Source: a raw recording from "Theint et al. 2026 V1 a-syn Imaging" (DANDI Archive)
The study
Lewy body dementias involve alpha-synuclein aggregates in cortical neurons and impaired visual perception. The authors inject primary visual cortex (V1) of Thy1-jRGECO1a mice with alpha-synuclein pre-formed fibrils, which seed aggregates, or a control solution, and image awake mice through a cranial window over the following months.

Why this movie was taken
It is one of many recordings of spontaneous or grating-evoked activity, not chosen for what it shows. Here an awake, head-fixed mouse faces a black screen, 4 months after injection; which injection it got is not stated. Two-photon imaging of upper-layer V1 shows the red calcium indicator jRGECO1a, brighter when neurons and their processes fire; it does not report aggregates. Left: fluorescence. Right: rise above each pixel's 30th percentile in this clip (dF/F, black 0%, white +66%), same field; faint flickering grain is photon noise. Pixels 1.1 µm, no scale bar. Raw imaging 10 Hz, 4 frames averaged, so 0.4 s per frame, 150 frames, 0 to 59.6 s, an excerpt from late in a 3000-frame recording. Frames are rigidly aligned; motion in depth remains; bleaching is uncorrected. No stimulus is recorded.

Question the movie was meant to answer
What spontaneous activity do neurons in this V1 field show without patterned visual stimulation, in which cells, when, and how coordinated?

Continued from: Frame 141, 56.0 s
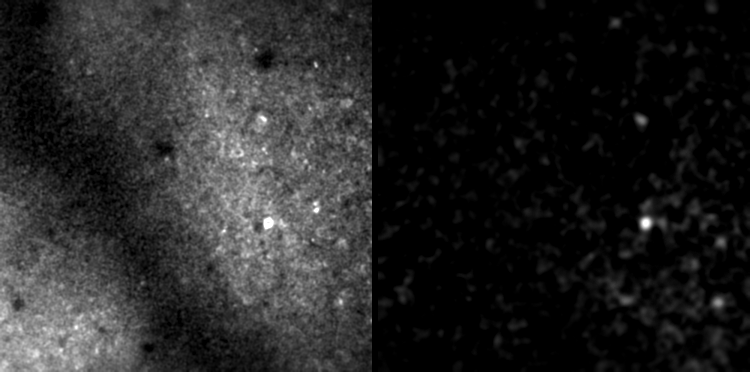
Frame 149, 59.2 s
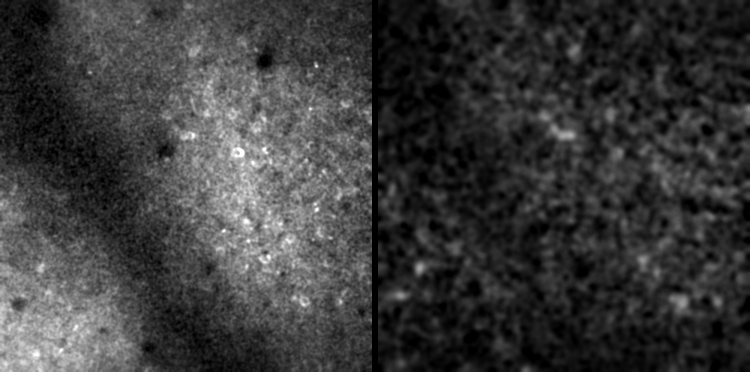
The neurons pass activity to a scattered group, fall quiet together, and then the neuropil recovers across the field. By 56.4 s the soma that stood out at 56.0 s keeps about 40% of its signal, an ordinary decay after a burst. A soma near the field's edge that was weaker at 56.0 s strengthens, joined by one low in the brighter tissue and others across the shadow. They rise while the neuropil is 2-5% below its median, so they probably spiked, and most have cleared by 56.8 s.

By 57.6 s the neuropil is 6-11% below its median and hardly any soma is raised, a lull like those earlier in the clip. A few cells near the borders are active at 58.4 s. By 59.2 s the neuropil is 3-9% above its median, more in the brighter tissue than across the shadow, with only weak somata. Rings, puncta and vessel profiles are unchanged, so shared input has probably resumed. An elongated signal beside the mid-field vessel includes one of the two cells active at 41.6 s. The crisp central ring barely rises, so most somata stay near rest while the neuropil recovers.

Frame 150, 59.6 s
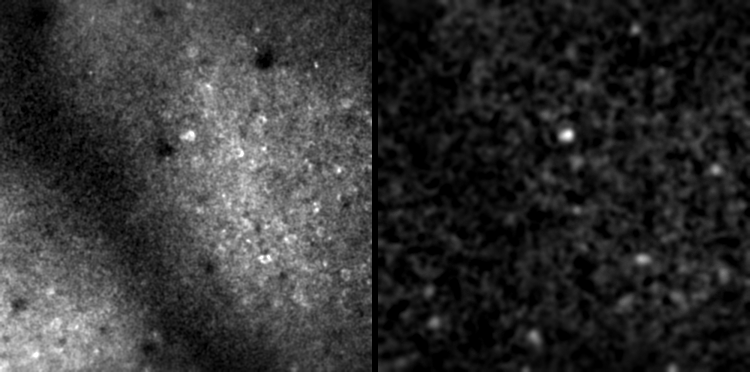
One neuron beside the mid-field vessel probably fires as the clip ends, the clearest candidate for spiking in this last interval. At 59.2 s it was the brighter end of a modest, elongated signal. By 59.6 s its soma has about doubled its signal and far exceeds every other cell, while the fainter extension toward its neighbour fades and the surrounding neuropil dims. Rising against that trend suggests added spikes. With no later frame, its decay cannot be followed.

A ringed soma low in the brighter tissue rises modestly, as do a few scattered spots across the shadow and near the field's edge. They are far apart and weak, so they are poor evidence of coordination. The neuropil drops from 3-9% above its median to 0-4% above it within 0.4 s. The shared rise at 59.2 s was therefore as brief as earlier ones, while the central ringed soma stays near its resting brightness.

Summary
Pyramidal neurons in this V1 patch exchange recurrent, thalamic and state-dependent input. When one spikes, calcium enters and jRGECO1a brightens; here strong somatic signals typically fell to about 40% within 0.4 s and a tenth within 0.8 s. Throughout the minute, small, mostly scattered groups of somata took turns being active, about five of 165 cell-sized sites per frame. The clearest spiking was a cell climbing steadily from 38.8 to 40.0 s, cells toward the field's edge at 31.2-32.8, 36.4-37.2 and 42.4-43.6 s, and one across the vessel shadow at 52.4-53.6 s. The neuropil rose and fell across the field, from about 12% below to 8% above its median, with lulls as at 12.4, 28.0, 41.2 and 57.6 s. Rings and vessels looked alike in lulls and peaks, and puncta and vessel interiors changed less than the neuropil. Shared axonal and dendritic calcium is therefore a likelier cause than depth motion or a uniform brightness change.

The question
The movie answers much of this. Without patterned stimulation, activity is sparse and shifts between cells on both sides of the shadow, mostly in bursts lasting one or two frames. Coordination is modest but real: active-cell counts varied about twice as much as independently timed cells would give, peaking at 17 at 42.4 s and 16 at 46.8 s, and more cells were active when the neuropil was bright (correlation 0.58). No burst recruited most of the field. The source of the shared drive is unknown because behaviour was not recorded. Nothing here indicates which injection the mouse received or any effect of alpha-synuclein.

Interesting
Neuropil lulls and rebounds take as little as 0.4 s. They may follow arousal or fast cortical state changes. I am fairly confident that they are not focus shifts, since static structure did not change, but not of their cause. Recording pupil, running and field potential alongside a calcium-insensitive fluorophore would test it.

Neuropil is sometimes local: strongest in the lower brighter tissue with a somatic cluster at 25.6 s, and across the shadow at 34.4 s. Neighbours also fired together at 41.6 and 50.8 s. They may share local input. Confidence is low, because over the clip close pairs were no more correlated than distant ones, though subtracting local background could hide this. Longer recordings or paired electrophysiology could test it.

The central soma is a bright, crisp ring with little dF/F for much of the clip, as at 35.2 and 44.4 s, yet has clear transients at 27.2 and 29.2 s. It may express more indicator or have high resting calcium. Confidence is low. Lifetime imaging with a suitable calcium sensor, or targeted electrical recording, could separate these possibilities.

